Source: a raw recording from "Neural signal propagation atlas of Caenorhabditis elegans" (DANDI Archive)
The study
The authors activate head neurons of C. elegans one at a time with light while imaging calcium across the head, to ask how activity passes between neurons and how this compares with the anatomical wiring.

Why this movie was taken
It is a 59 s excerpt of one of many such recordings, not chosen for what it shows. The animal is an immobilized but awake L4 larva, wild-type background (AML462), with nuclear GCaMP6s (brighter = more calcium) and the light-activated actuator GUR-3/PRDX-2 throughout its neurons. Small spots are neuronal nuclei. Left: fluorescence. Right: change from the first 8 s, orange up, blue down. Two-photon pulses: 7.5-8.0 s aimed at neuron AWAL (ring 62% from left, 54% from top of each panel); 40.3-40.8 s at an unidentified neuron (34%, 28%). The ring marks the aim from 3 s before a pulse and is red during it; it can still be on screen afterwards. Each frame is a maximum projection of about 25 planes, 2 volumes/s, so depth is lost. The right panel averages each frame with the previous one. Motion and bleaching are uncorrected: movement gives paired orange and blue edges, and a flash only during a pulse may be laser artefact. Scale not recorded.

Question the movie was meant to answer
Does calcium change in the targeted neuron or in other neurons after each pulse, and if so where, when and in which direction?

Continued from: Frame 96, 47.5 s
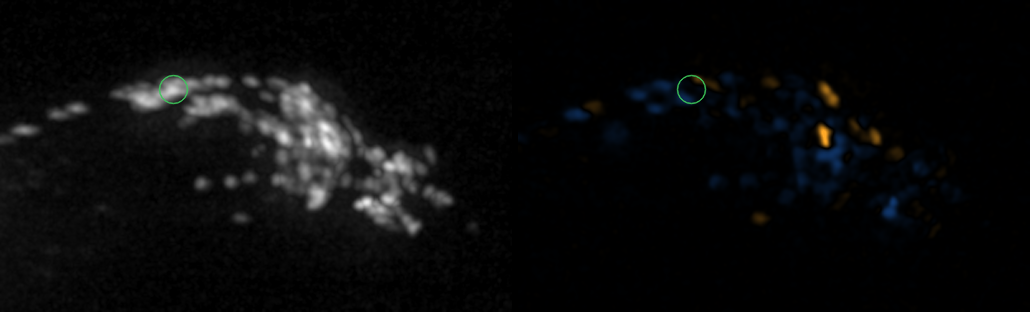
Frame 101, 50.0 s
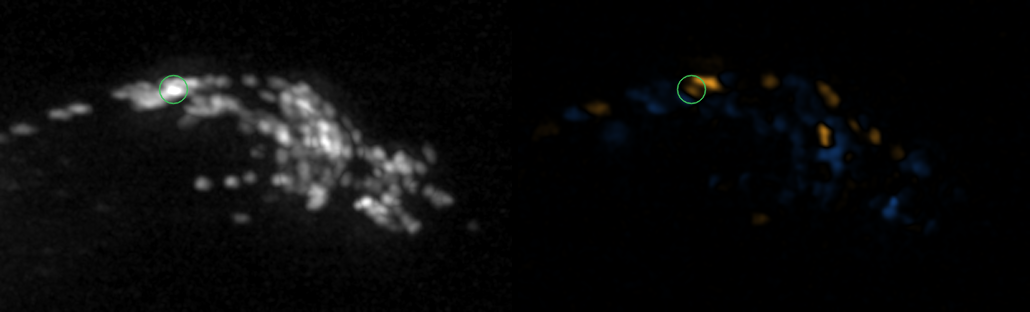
The neuron at the front edge of the second target now carries its strongest elevation since the pulse. It rises again from 48 s and is highest at 50 s, nearly ten seconds after the light; the aimed nucleus also brightens, with a weaker rise inside the ring that is no larger than its own fluctuations before the pulse. Growth this late, in darkness, cannot be laser flash. Slow GUR-3/PRDX-2 signalling or recruitment of a coupled neighbour could produce it, but the long, uneven delay equally fits spontaneous activity.

The timing favours a network change: the neighbour climbs while the cells that had been active together decline. The nucleus at the front of the central ganglia has more than halved its elevation since its peak, and an anterior nucleus and the isolated dorsal one, which peaked near 42 s and only rebounded briefly at 48.5 s, are fading too. The nucleus between target and central ganglia peaks at 49.5 s, so no ordered spread from the target is evident. A faint flicker close behind AWAL at 49.5 s belongs to a neighbouring nucleus; AWAL itself stays below its pre-pulse mean.

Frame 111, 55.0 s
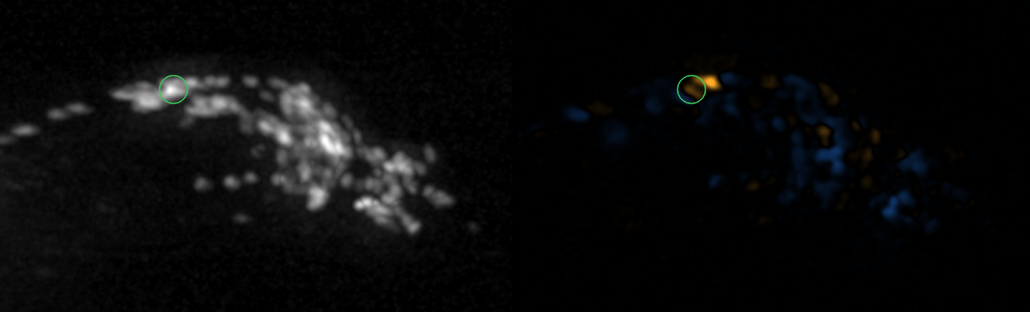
The neuron at the front edge of the second target now holds a sustained calcium elevation more than 14 s after the light. It stays above its mean throughout this interval and is strongest from about 53.5 s, while the front central-ganglia nucleus, the ventral-edge nuclei, an anterior nucleus and the isolated dorsal nucleus all weaken by 55 s. The two sides move in opposite directions over many seconds, so a real rise in calcium is more likely than a tissue shift, and a spontaneous exchange between groups of active neurons becomes a serious explanation.

The aimed nucleus does not match its neighbour: it flickers, brighter at 51 and 53.5 s and dimmer at 51.5, 54 and 55 s, and its weak elevation is no greater than the one it showed before stimulation. Reversals within half a second look like movement. The persistent riser may therefore be an adjacent neuron, slowly driven by stray light or coupling to the target, or simply spontaneously active; its late onset leaves causation open.

Nothing spreads in order from this cell. AWAL stays about a third below its pre-pulse mean, and a pair of anterior nuclei are lowered similarly. These losses exceed the typical nucleus's, so lower calcium is possible, but movement in depth and local bleaching are not excluded.

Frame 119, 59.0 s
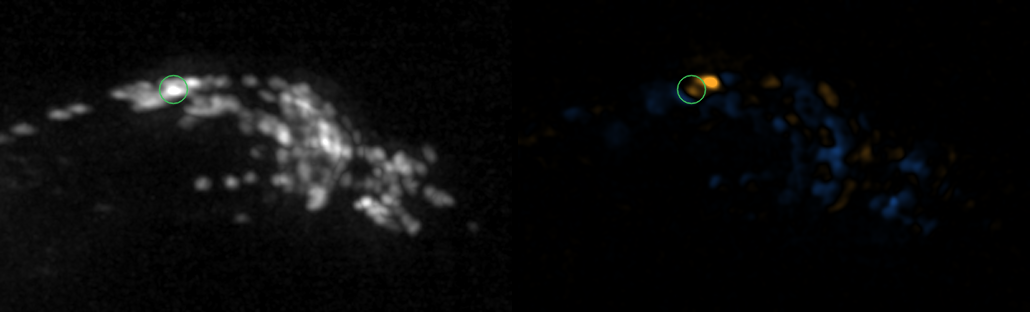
The neuron at the front edge of the second target keeps its calcium high to the end of the recording, 18 s after the light. It stays above its mean throughout and is strongest at 59 s, with no sign of decay, so a brief shift through the sampled planes does not explain it. It is probably a depolarized cell beside the aimed one, but whether stray light, coupling or spontaneous activity set it off remains open: its rise came over four seconds late, built unevenly, and coincided with the fading of the coordinated event elsewhere. That event is now nearly over, with the front central and isolated dorsal nuclei close to their means.

The aimed nucleus still flickers, brighter at 55.5, 57 and 59 s and dimmer between, with no more net elevation than before its pulse, so its own response is unproven. The rearmost cord nuclei also come and go, probably through movement.

AWAL has not risen again and ends about a third below its pre-pulse mean; its delayed, slowly declining rise is the clearest evoked response here. The transient follower behind it is suggestive only. Most decreases are small, but AWAL, some neighbours and a pair of anterior nuclei are lower by a third or more. Since none starts at the second pulse, and bleaching or depth shift could contribute, evoked inhibition is not shown.

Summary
Neurons in the worm's head signal through synapses, gap junctions and neuropeptides. Depolarization admits calcium, which nuclear GCaMP6s reports slowly. Before stimulation the network showed only weak, scattered changes, mostly movement. AWAL was lit at 7.5-8.0 s. Its calcium was near baseline at 9 s, clearly raised by 10 s and highest near 14 s, about 150% above baseline. It then sagged slowly, to about 100% at 25-28 s and 60% at 34 s, fell faster to baseline by 37 s and ended about a third below its pre-pulse mean; the brief dips along the way were movement. A neuron just behind AWAL rose from 10 s and was nearly gone by 17.5 s, while AWAL stayed high. From about 32 s, scattered nuclei in the central ganglia, along the ventral edge, in the anterior group, in the cord and on the presumed dorsal side rose together, crested mostly between 41 and 46 s and faded over the next ten seconds. The second pulse, at 40.3-40.8 s, came after this event began and gave a brief laser flash. The aimed nucleus stayed near baseline at first, then flickered no higher than before its pulse; its front neighbour rose unevenly from 45 s and was still high at 59 s.

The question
The movie answers partly. AWAL's calcium rises after its pulse: the elevation grows in darkness from 9.5 to 14 s and lasts until about 36 s. For other neurons, the best candidate is the cell just behind AWAL, up half a second later and for about seven seconds, but one trial cannot separate transmission from stray excitation or coincidence. A faint rise in front of AWAL precedes AWAL's own, so it is not clearly downstream. The second target shows no prompt response from 41.5 to 42.5 s. Its neighbour's rise (from 45 s) looks real but is too late to assign to the pulse, and grows as the coordinated event fades. Most decreases are small; AWAL, some neighbours and a pair of anterior nuclei fall by a third or more, but bleaching and depth shift are not excluded, so evoked inhibition is not shown.

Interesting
1. AWAL stays elevated for more than 25 s after a half-second pulse, declining slowly and then faster from about 34 s. Lingering GUR-3/PRDX-2 signalling or AWAL's own calcium entry could sustain it; AWA neurons are known to fire calcium-mediated action potentials (PMC7704255). I am confident of the duration, less of the faster ending. Varying pulse length, recording voltage, and reducing EGL-19 calcium channels in AWAL would test it.

2. The presumed follower fades while AWAL stays high, suggesting adapting or depressing transmission. In other work AWA excites the interneuron AIA through gap junctions, but unreliably when AWA alone is driven (PMC6894930), so even a true partner may respond inconsistently. Confidence is low to moderate. Repeated pulses, control pulses beside AWAL, and mutants for synaptic release (unc-13) or gap junctions (unc-7, unc-9) would help.

3. Several scattered neurons rose together as AWAL declined, and the second target's neighbour rose as they faded. They could belong to a spontaneous brain state, like the long, opposed activity of AVA and RME neurons in other recordings (PMC13661047), which may also shape AWAL's recovery. I am fairly confident that the rises are coordinated, because they ramp smoothly over seconds, and much less of their identity or of any link to AWAL. Motion correction with a calcium-insensitive marker, NeuroPAL cell identities and long unstimulated recordings would test it.

